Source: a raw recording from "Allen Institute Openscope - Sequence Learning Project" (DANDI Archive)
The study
Head-fixed mice on a running wheel passively watch three 2 s natural movie clips (A, B, C) while two-photon imaging covers four visual cortical areas at two depths each. It asks whether cortical neurons come to predict a learned sequence, and whether this is common to several areas.

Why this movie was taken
It is one of many recordings, not chosen for what it shows. Awake male mouse 680787 (102 days; Cux2-CreERT2;Camk2a-tTA;Ai93, GCaMP6f in upper-layer excitatory neurons, brighter when a cell fires), anteromedial area (AM), 257 µm deep, 53 min into a training session, in the random-order block after 500 A-B-C repeats; two earlier training sessions. Left: fluorescence, fixed contrast. Right: dF/F against each pixel's clip median, black 0% to white +25%; decreases are not shown. Flickering speckle is noise. Four raw frames averaged per frame, about 0.42 s apart, 0-59.26 s; smoothed; motion-corrected by the authors; 1.17 µm pixels. Running speed is 0 throughout. Onsets, every 2 s: grey -1.2, then from 0.8 s C, grey, B, A, C, B, A, C, A, B, B, B, B, A, B, C, grey, C, grey, C, A, B, grey, grey, B, grey, A, C, B, C (58.9 s).

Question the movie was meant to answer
Which cells, if any, change in brightness, when, and is there any relation to the clips or grey screen?

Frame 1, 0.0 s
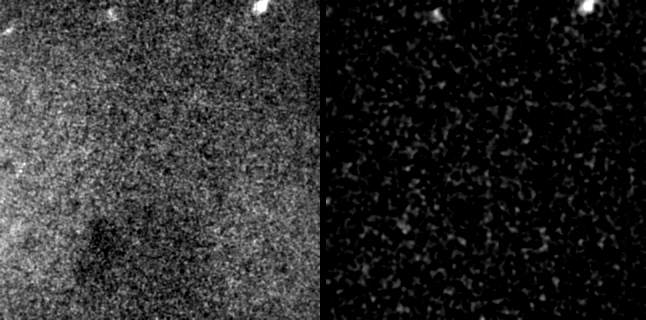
This patch of cortex belongs to AM, a higher visual area, where upper-layer excitatory neurons combine input from primary visual cortex and its neighbours with feedback and internal-state signals. Each spike opens voltage-gated calcium channels; calcium binds GCaMP6f and the cell brightens within tens to hundreds of milliseconds, then fades over roughly a second as calcium is cleared, longer after a burst. Firing here is typically sparse, and small events are easily missed: in this mouse line, at population-imaging resolution, only about 16% of single spikes and 24% of spike pairs were detected [PMC8060029]. The mouse has seen A-B-C many times, so random order, with grey gaps, can test whether neurons follow the clip itself or its expected place in the sequence. The animal is still, which removes running as a drive, though arousal can still vary.

Now, 1.2 s into a grey screen, most of the population shows no detectable calcium rise: the neuropil is diffuse and few somata stand out. Two cells along the upper edge are the exception, both above their own medians, by roughly 10%. They may be firing during grey or still clearing calcium from earlier spikes; one frame cannot separate these. A third bright spot at the upper left corner shows no clear dF/F rise, so it is probably near its usual level. The dark zone in the lower part is probably the shadow of an overlying blood vessel.

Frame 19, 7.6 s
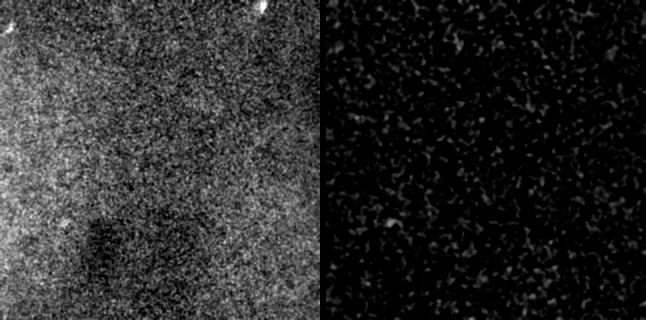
The left-hand upper-edge cell fires a strong burst during C and a smaller one in the grey that follows. It is modestly raised at first, then jumps above the dF/F ceiling at 1.7 s, 0.9 s into C, with fluorescence about 29% above its median. It then falls in steps through 2.1, 2.5 and 2.9 s to a weak remnant in grey. That course fits GCaMP6f loading during several spikes and then being cleared. A second rise, to about 15%, comes at 4.6 s, just before grey gives way to B, and clears by 5.9 s. A neuron left of the vessel shadow may rise faintly in that frame too. With activity in grey as well as C, one presentation cannot show tuning.

The right-hand cell instead declines steadily from the start and reaches its median by 2.1 s, as expected if calcium from spikes at or before the start was being cleared. It stays bright in raw fluorescence, so its resting signal is high, perhaps from strong GCaMP6f expression, and brightness alone does not mean firing. A small rise at 5.5-6.3 s, in B, is close to the noise.

A small spot beside the dark zone brightens at 7.6 s, 0.8 s into A; it may be a cell starting to fire, and needs a repeat. Most of the population shows no detectable change.

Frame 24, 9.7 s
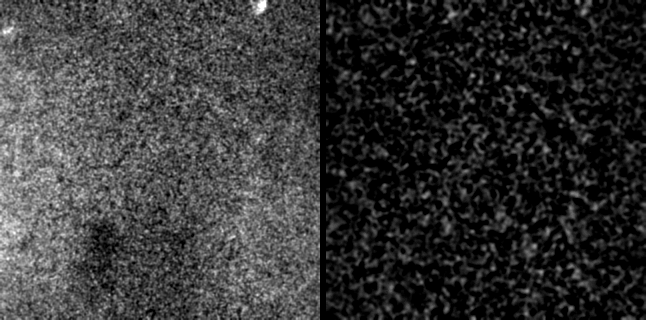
The population stays quiet through the A-to-C change at 8.8 s: no soma shows a sustained calcium rise. The small spot beside the vessel shadow is gone by 8.0 s, with A still playing. GCaMP6f can fade that fast after one or a few spikes, but a signal confined to one averaged frame could equally be noise, so this was not clearly a cell starting to fire.

What does change is diffuse. Weak dF/F is low at 8.8 s, then denser across nearly the whole field at 9.2 and 9.7 s, 0.4 to 0.9 s into C, a rise of about 3% in mean fluorescence. This could be a small rise in neuropil calcium, from many axons and dendrites driven by the clip or by arousal, but slight axial brain movement or screen light could also produce it. It needs to recur with later C onsets.

Neither upper-edge cell rises clearly above this background. The left-hand cell burst 0.9 s into the previous C, and at the same phase of this C it stays near its median, so C does not drive it on every presentation.

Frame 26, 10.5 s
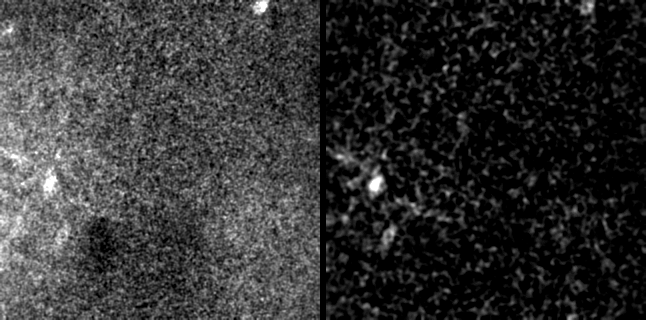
A local group of neurons becomes active late in clip C. A cell to the left of the vessel shadow starts to brighten 1.3 s into C and exceeds the dF/F ceiling by 1.7 s, in raw fluorescence too. Calcium building over two successive frames fits a burst far better than noise. Below it, a weaker cell appears as a ring, as expected when GCaMP6f fills the cytoplasm but not the nucleus, and elongated signal nearby probably comes from dendrites or axons.

These neighbours may share input about a late feature of C, or have fired spontaneously together. A small axial shift bringing them into focus is also possible, although the change is mostly local.

The left-hand upper-edge cell, which burst midway through the previous C, stays near its median up to 1.7 s into this one, so it has sat out nearly the whole clip and reliable C tuning is unlikely; the right-hand one rises modestly. The diffuse signal recedes over much of the field, so it was brief.

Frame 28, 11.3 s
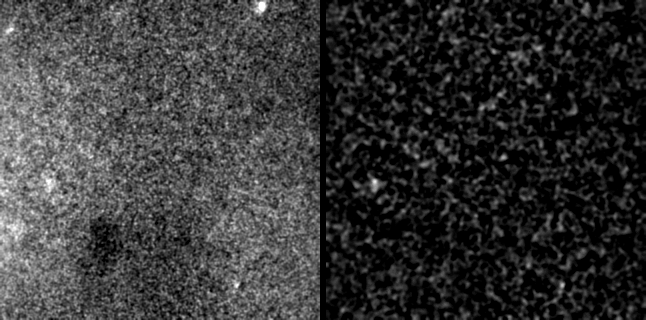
The strongly active neuron left of the vessel shadow has probably stopped its burst and is clearing calcium. It remains near the dF/F ceiling at 10.9 s, just 0.1 s into B, then is only weakly raised at 11.3 s. A rise across two frames followed by a graded fall suits GCaMP6f after a short burst; the cell shows no new rise to B, so its signal at B onset is carry-over from late C.

Its weaker companions behave differently: the ring-shaped cell and nearby processes largely vanish within one frame. A few spikes could decay below the noise that fast, but their joint loss, along with the right-hand upper-edge cell's modest rise, keeps a brief focus shift possible for them.

Weak diffuse dF/F is sparse at 10.9 s and denser at 11.3 s, 0.5 s into B, resembling the rise after C began. If it is neural, it may follow clip changes generally rather than C; movement or screen light remain alternatives. A tiny new spot at lower right needs a second frame.

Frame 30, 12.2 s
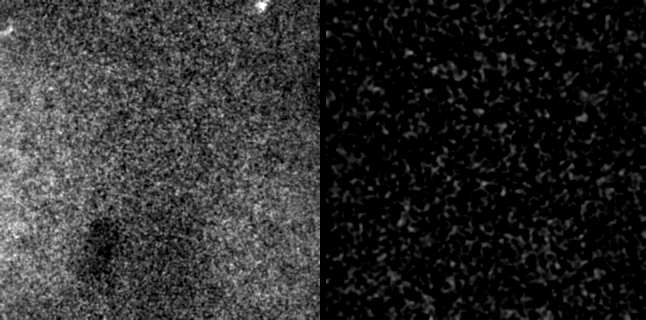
The neuron left of the vessel shadow has finished clearing its calcium. Its last weak signal at 11.3 s is gone by 11.8 s, 1.0 s into B, in both raw fluorescence and dF/F, and does not return by 12.2 s. The fall from above the dF/F ceiling to background therefore took about a second, as expected for GCaMP6f after a short burst, with no sign that B drives this cell up to 1.4 s after its onset. Whether late C drives it must wait for the next C, from 14.8 s.

The tiny lower-right spot is also gone by 11.8 s, so it remains an unconfirmed single-frame event. No other soma rises above the speckle, and the upper-edge cells stay near their medians.

The diffuse rise early in B lasted only one averaged frame, shorter than the two-frame rise after C began. This weakens the case for a stereotyped neuropil response to clip changes; a brief arousal fluctuation, brain movement or screen light remains possible.

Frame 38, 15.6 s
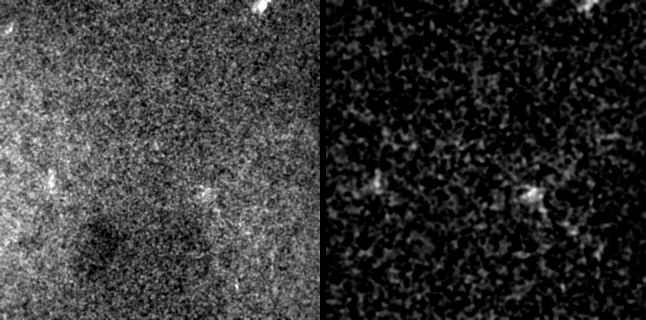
The population was quiet through most of A, then several neurons became active around the onset of C. A small cell near the middle of the patch is weakly raised at 14.7 and 15.1 s, starting about when A ends. The neuron left of the vessel shadow, the one that burst late in the previous C, is raised at 15.1 s, 0.3 s into C, and still at 15.6 s. Another, above and right of the shadow, becomes the brightest cell at 15.6 s. Raw fluorescence rises in each, which suggests spiking, and the last cell's signal trails outward, perhaps along a dendrite. The right-hand upper-edge cell also rises over both later frames.

The left-of-shadow neuron has now fired during two successive C clips, but about a second earlier in this one, so it is not locked to one moment of C; arousal or ongoing network activity could recruit these cells. A focus shift could contribute to their joint appearance, though the staggered timing favours firing.

Weak diffuse dF/F is denser at 13.4 s, 0.6 s into A, sparse by 14.3 s, and denser again in early C. Having now followed four successive clip onsets, it may be onset-related, but screen light or movement remains possible.

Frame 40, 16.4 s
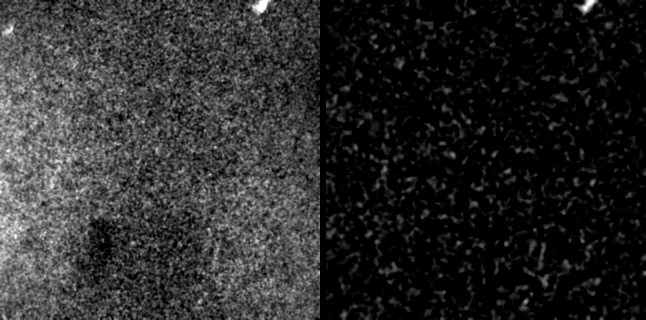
The neurons that lit up around C onset fall silent within the same clip, while the right-hand upper-edge cell becomes more active. The cell left of the vessel shadow is lost in the noise by 16.0 s. The one above and right keeps only a weak remnant then and is gone by 16.4 s, along with the signal along its possible dendrite. Decay in under a second fits only a few spikes, although a brief focus shift could have shortened it.

The right-hand upper-edge cell stays raised at 16.0 s and reaches its strongest dF/F of this clip at 16.4 s, 1.6 s into C, suggesting continued or renewed firing. The field edge cuts through it, so a slight brain shift could exaggerate the rise.

The cell left of the shadow burst 1.3-1.7 s into the previous C, yet at this phase it has already cleared an event that began 0.3 s in. The same clip therefore finds it active at different moments, which argues against a response to one late feature of C. Diffuse dF/F is again sparse.

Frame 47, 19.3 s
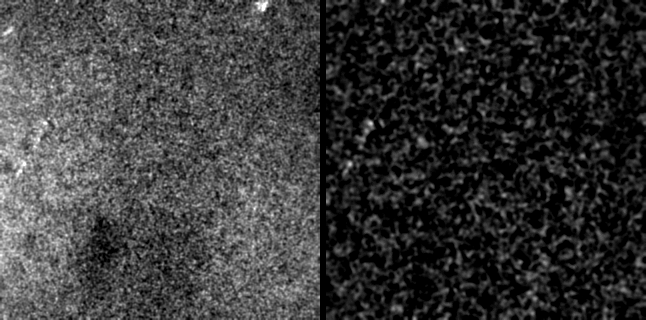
The right-hand upper-edge cell clears its calcium as C gives way to A, while fluorescence later rises weakly across the whole patch around the A-to-B change. The cell is still raised at 16.8 and 17.2 s, the first 0.4 s of A, against a field that is unusually dim, and is back near its median by 17.7 s, as expected for GCaMP6f after firing stops, so A does not sustain it.

This A onset, at 16.8 s, brings no diffuse rise: dF/F stays sparse through 17.7 s. That breaks the run of four onsets and weakens an onset-related reading. The field then becomes much denser at 18.9 s, only about 0.1 s into B, and more so at 19.3 s. Such an early start leaves little time for a visual response, so arousal, screen light or movement are good alternatives.

At 19.3 s two small, roughly aligned streaks appear near the left edge in both signals. They may be parts of one active dendrite or axon, but a slight focus shift could expose them, since the two bright edge structures also change shape. They need a second frame.

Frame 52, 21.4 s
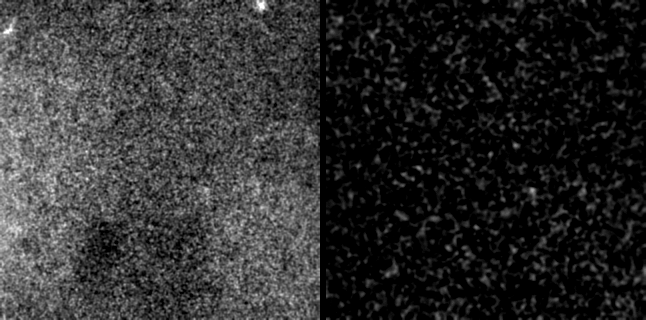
Several neurons become active together late in clip B, and one stays active into its immediate repeat. At 20.6 s, 1.8 s into B, the structure at the upper left corner exceeds the dF/F ceiling, its first clear rise. The neuron above and right of the vessel shadow, the one active in early C, brightens too, with a weaker patch below and to its right. The corner structure falls steadily and is near its median by 21.4 s. The neuron drops from about 11% to 7-8% and holds there through 21.4 s, 0.6 s into the repeat, longer than calcium from a single brief event should last, so it probably fired again.

Earlier B presentations showed no such late activity, and it starts before the repeat at 20.8 s, so it probably reflects spontaneous or state-driven recruitment. A brief focus shift may have exaggerated the corner's peak. Diffuse dF/F is likewise dense before and just after that onset, then sparse by 21.4 s, further weakening an onset-locked response.

Of the two left-edge streaks, only the lower persists, faintly, to 20.2 s, so a passing neurite signal or a focus shift remains possible.

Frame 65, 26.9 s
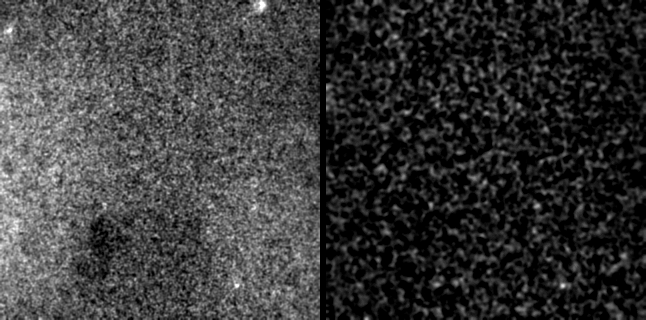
Firing stays weak through the repeated B clips, with no soma in a strong burst. The neuron above and right of the vessel shadow is still raised at 21.9 s, 1.1 s into the second B, and has cleared by 22.3 s. It is weakly raised again at 23.1-23.5 s, early in the third B, but not at 25.2 s in the fourth, so B does not drive it reliably. The small cell near the middle of the patch rises weakly at 24.0-24.8 s, from 1.2 s into the third B; it was earlier raised around C onset. The corner structure shows no new rise up to 1.6 s into these repeats, so its 20.6 s event was probably spontaneous or state-driven.

A tiny structure at lower right, where a single-frame spot appeared at 11.3 s, is active at 24.4 s, late in B, and again at 26.9 s, just after A begins, in both signals. Recurrence at one site makes noise unlikely. It looks smaller than a soma, so it is probably a neurite or the edge of an out-of-focus cell.

Weak diffuse dF/F is sparse at 25.2 s but dense across the field at 26.9 s, only about 0.1 s into A. Such an early rise again leaves arousal, screen light or movement as strong alternatives to a visual response.

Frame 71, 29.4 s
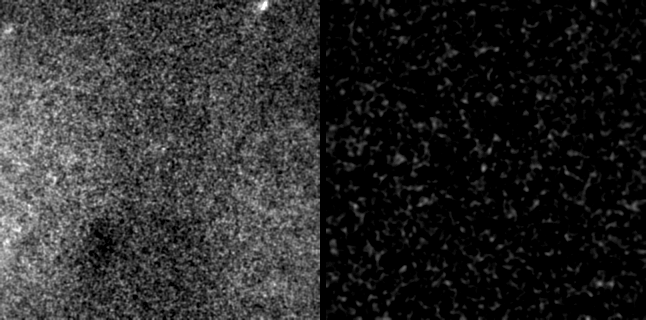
A small neuron near the middle of the patch probably fires weakly in the second half of A. It is faint at 27.7 s, 0.9 s into the clip, clearest and soma-sized in both signals at 28.2 s, reduced to a compact spot by 28.6 s and close to the noise after B begins. That rise and fade fit GCaMP6f reporting a few spikes then clearing calcium, better than single-frame noise. The cell sits apart from the one above and right of the vessel shadow. It was itself weakly raised around C onset at 14.7-15.1 s and in B at 24.0 s, so its activity during three different clips argues against simple clip tuning.

The tiny lower-right structure is silent by 27.3 s, so its second event was brief.

Weak diffuse dF/F peaks again at 28.2 s, mid-clip, then becomes very sparse at 29.4 s, 0.6 s into B. Both points further weaken an onset-locked response. The right-hand upper-edge cell narrows at 29.4 s, so slight brain movement may contribute to the field-wide drop.

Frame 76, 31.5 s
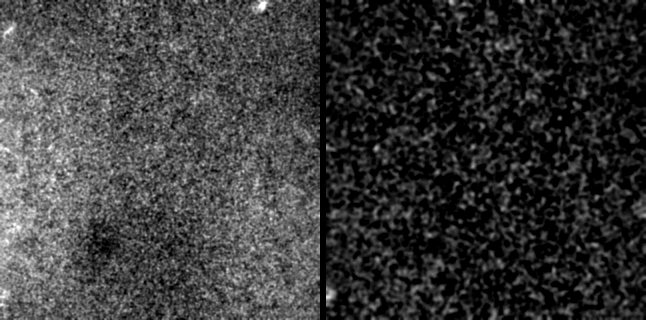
The population stays nearly silent through the rest of B, then one neuron probably fires weakly just after C replaces it at 30.8 s. The small cell near the middle of the patch is raised at 31.1 s in both signals and lost in the noise by 31.5 s, as a few spikes might produce. It was also raised around the start of C at 14.7-15.1 s, but not clearly in early C at 8.8 to 9.7 s, and it has been active in A and B, so reliable C tuning remains unsupported.

Weak diffuse dF/F stays sparse until 30.3 s, begins to rise around the clip change and is dense at 31.1 and 31.5 s. This third C onset with denser signal keeps a visual contribution possible, though the rise may start slightly before C, and arousal, screen light or movement could explain it.

A compact spot at the lower left edge appears in both signals at 31.5 s and needs a second frame.

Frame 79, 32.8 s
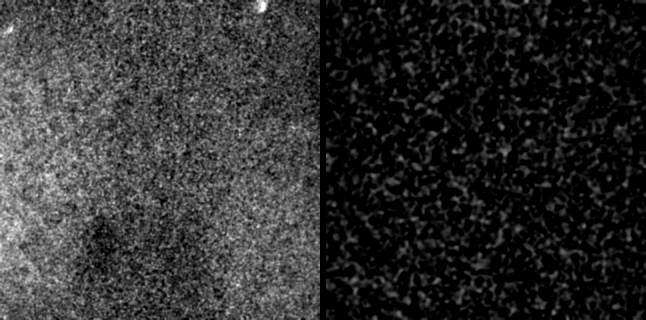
The population falls quiet through the second half of C, and the cells that once fired during this clip are not recruited again. The neuron left of the vessel shadow, which burst 1.3-1.7 s into one C and fired 0.3 s into another, stays at background at 32.4 s, 1.6 s into the clip. The left-hand upper-edge cell, which burst 0.9 s into the first C, is near its median at that phase too, and the right-hand one does not clearly rise. Those events were therefore probably spontaneous or state-driven.

The compact lower-left spot is gone by 31.9 s, along with several fine bright structures along the left edge. Their joint loss suggests a slight focus shift, although brief neurite activity remains possible. A tiny lower-right structure brightens in both signals at 32.4 s only; it is probably the one active at 24.4 and 26.9 s, a likely neurite.

Weak diffuse dF/F persists at 31.9 s, thins at 32.4 s and is sparse at 32.8 s, as grey begins. The decline therefore starts before C ends, so loss of the clip does not explain it; waning arousal or movement could.

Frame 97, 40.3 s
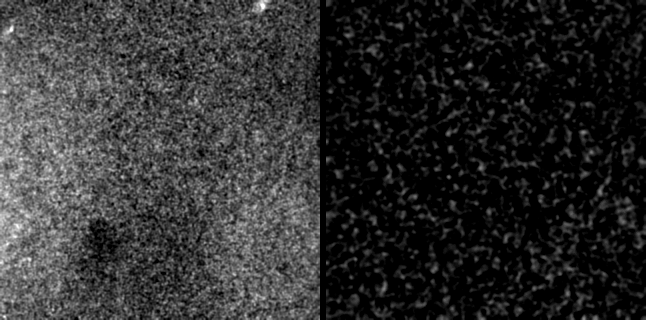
Weak activity passes between several cells, in C and in grey alike. A soma in the upper middle of the patch rises about 11% at 35.7 s, 0.9 s into C, and fades by 36.6 s. The small mid-patch cell then becomes active at 36.1 s, 1.3 s into the same C, stays raised into grey at 37.4 s and clears by 37.8 s; it rises again at 39.1-39.5 s, just after the next C begins. Between these, the left-hand upper-edge cell has a clear transient at 38.2-38.7 s, 1.4 s into grey, the same cell that burst in the first C, so it does not need a clip to fire. Two small streaks near the left edge, seen together at 19.3 s, reappear at 38.7 s, so they probably belong to one neurite or to structures that enter focus together.

Early C has now coincided with mid-patch activity three times, but the cell is silent at 35.3 s, 0.5 s into the first of these C clips, and has fired in A and B. A weak, unreliable preference for C is possible; chance spontaneous firing is too.

Weak diffuse dF/F is dense at 34.0 s, 1.2 s into grey, and sparse at 35.3 s, after C starts, which argues against a consistent C-onset response. At 37.8 s, also mid-grey, it is only patchy, so grey-screen light does not readily explain it; arousal or slight movement remains more likely.

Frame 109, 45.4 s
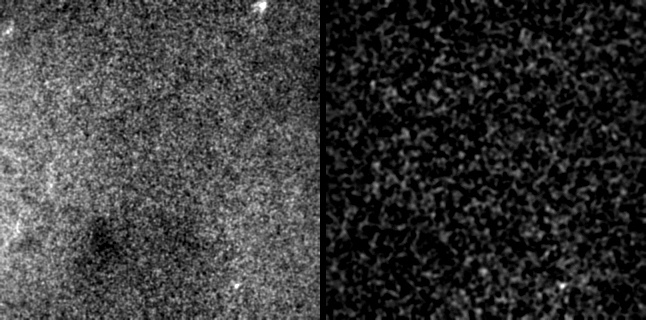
The small cell near the middle of the patch probably fires again, this time in A. Its soma is raised in both signals at 42.0 s, 1.2 s into A, leaves a weak remnant at 42.9 s, just after B begins, and is lost in the noise by 43.7 s. That repeats its rise at 28.2 s, at a similar phase of A, but it was not seen at this phase of earlier A clips and has also fired in C and B. Weak, unreliable spontaneous firing still fits better than clip tuning.

At 45.4 s, 0.6 s into grey, a tiny lower-right structure lights up in both signals, probably the one active before. Weak diffuse dF/F becomes dense in the same frame, after being sparse at 44.6 s, and fine processes appear near the left edge. This combination also occurred around 31.5 s, and the tiny structure brightened during dense signal at 26.9 s, so a slight focus shift may expose it. A brief arousal-related rise in neurite calcium remains possible.

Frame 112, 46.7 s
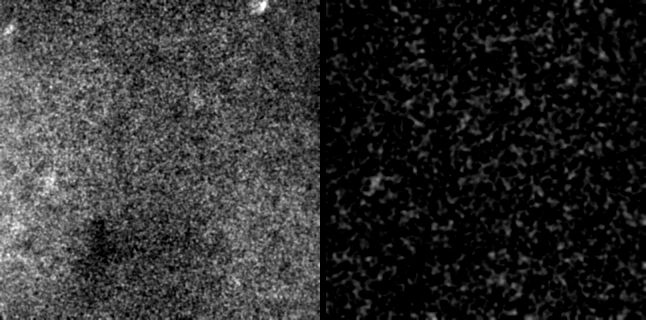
The neuron left of the vessel shadow fires a short burst during grey, with no clip on screen. Its signal is faint at 45.8 s, 1.0 s into grey, exceeds the dF/F ceiling in a compact core at 46.2 s, and leaves a weak, broader remnant at 46.7 s. Both signals show the rise, and the staged course suits GCaMP6f loading and clearing, although such a steep fall could include a slight focus shift. Weak surrounding signal and a short streak below and to its right may be neurites. This is the cell that burst late in C at 10.5 s and was active in early C at 15.1 s, so C is not required to drive it.

The right-hand upper-edge cell rises at 45.8 and 46.2 s too, then returns near its median, so shared state-driven input or movement is possible.

The tiny lower-right structure is silent by 45.8 s. Diffuse dF/F becomes sparse at 46.7 s with the screen still grey, so a screen change cannot explain that drop.

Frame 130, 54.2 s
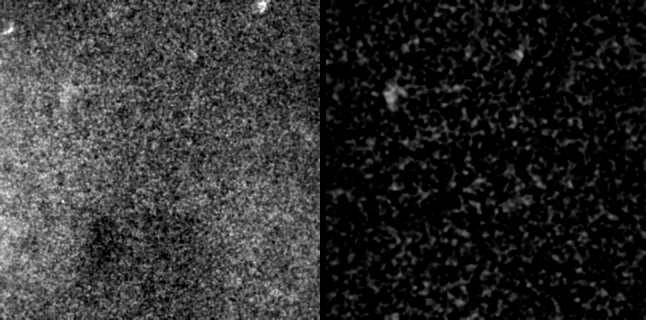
Firing stays sparse: one neuron bursts as B gives way to grey, and a second is active later, in A. The grey-period burst left of the vessel shadow has cleared by 47.5 s, and no soma clearly responds to B at 49.2 or 50.4 s. A compact soma in the upper middle of the patch, which rose briefly in C at 35.7 s, is already raised at 50.9 s, 0.1 s into grey, and exceeds the dF/F ceiling at 51.3 and 51.7 s, about 23% above its median, before collapsing by 52.1 s. So early a rise means it may have begun firing at the very end of B, or at the change itself, and it kept firing with no clip on screen. It is weakly raised again at 54.2 s.

The second neuron, toward the upper left, brightens in both signals at 53.4 s, 0.6 s into A, dips at 53.8 s and is raised again at 54.2 s, suggesting two small events. It lies farther from the shadow than the cell that burst at 46.2 s, so it is a different cell; A tuning is untested.

Weak diffuse dF/F is sparse 0.4 s into B, denser from late B until 51.7 s, then thin again by 52.5 s with the screen still grey, and only patchy in A. This favours arousal or movement over clip onset.

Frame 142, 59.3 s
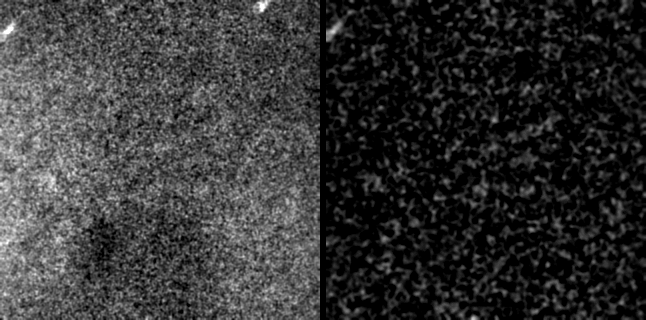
Late in clip C a scattered group of cells becomes active, and it changes membership as B plays. The neuron active toward the upper left in A has faded by 55.1 s, with only a faint trace at 55.5 s. At 56.7 s, just before B, the small mid-patch soma brightens in both signals with the neuron left of the vessel shadow and the tiny lower-right structure. The mid-patch cell stays raised, peaks at 58.0 s and is still raised at 58.4 s, suggesting continued or renewed firing into B.

The left-of-shadow neuron dips, then returns at 58.4 s with a stronger cell below it, at the site of the ring-shaped cell that joined its burst at 10.5 s. The two were paired late in C then and late in B now, so they may share input, but not input tied to one clip. The lower cell stays bright at 58.8 s and leaves at most faint remnants at 59.3 s, when the corner structure brightens, possibly through movement at the field edge.

Diffuse dF/F is already dense before this last C. Over this minute, sparse spontaneous or state-driven firing fits better than reliable clip responses, though weak tuning needs many more repeats to exclude.

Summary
Upper-layer excitatory neurons in AM combine visual input with feedback and internal state. When they spike, calcium enters and GCaMP6f brightens, then fades over about a second. Most of the patch showed no detectable rise, though in this mouse line, at this kind of resolution, most single spikes and spike pairs go undetected [PMC8060029]. The left-hand upper-edge cell gave the largest transient, 29% at 1.7 s in C, then smaller ones in grey at 4.6 and 38.2 s. One neuron left of the vessel shadow fired at least five times: late C (10.1-11.3 s), early C (15.1 s), grey (46.2 s), late C (56.7 s) and late B (58.4 s). A ring-shaped cell below it joined in at 10.5 and 58.4-58.8 s. Another, above and right of the shadow, fired in early C (15.6 s) and from late B into its repeat (20.6-21.9 s). A small mid-patch cell was weakly active about nine times, in A, B and C. An upper-middle cell rose in C (35.7 s) and burst at the B-to-grey change (50.9-51.7 s). Diffuse fluorescence rose and fell by 1-2% throughout, without a fixed relation to the screen.

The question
Partly answered. About nine somata or bright edge structures clearly change brightness, but none follows a clip reliably. The left-of-shadow neuron was active in three of seven full C clips, at different phases, and also in B and grey. The left-hand edge cell burst in the first C and then in none of the others. Strong events in grey show that clips are not required. The mid-patch cell is the best candidate for a weak preference: it rose during or at the start of five of seven full C clips, but also in two A and two B clips, and shuffling the clip labels shows this is compatible with chance (p about 0.2). Diffuse fluorescence did not differ between clips and grey, and its mean change at onsets was 0.2 ± 0.2%. One minute, with few repeats and small signals, cannot exclude weak tuning or test sequence prediction.

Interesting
1. The field-wide signal waxes and wanes within one to a few seconds in a stationary mouse, dense at 26.9 and 34.0 s and sparse at 29.4 and 46.7 s. It could be state-linked activity of axons and dendrites; in V1, stimulus-independent neuropil signals are coherent over at least 200 µm and depend on brain state [PMC5519560]. Its absolute size is larger where the tissue is brighter, and it changes within grey, so uniform screen light is unlikely to be the whole cause; axial movement could still contribute. Confidence is low. Compare it with pupil size, an activity-independent fluorophore and the simultaneously recorded planes.

2. Small groups of separate cells become active within about a second of each other (10.5, 15.1-15.6, 20.6, 58.0-58.8 s), and the left-of-shadow neuron and the ring-shaped cell below it pair up twice. They may be transient ensembles sharing input. The clustering exceeds chance when the cut-off edge structures are included (p about 0.02) but not clearly without them (p about 0.15), so confidence is low. The surrounding image is no sharper when cells are active, which argues against focus shifts as the main cause. Test whether the groups recur over the whole session.

3. The right-hand upper-edge cell and the corner structure stay bright even when dF/F is near zero, unlike the left-hand edge cell, whose resting signal is ordinary. They may express more GCaMP6f, or have high resting calcium or poor health. Both are also bright in a recording of this patch a day later. I am fairly sure of the brightness, not its cause; the corner may not be a soma. A z-stack, checks for nuclear filling, and transient decay times would help.

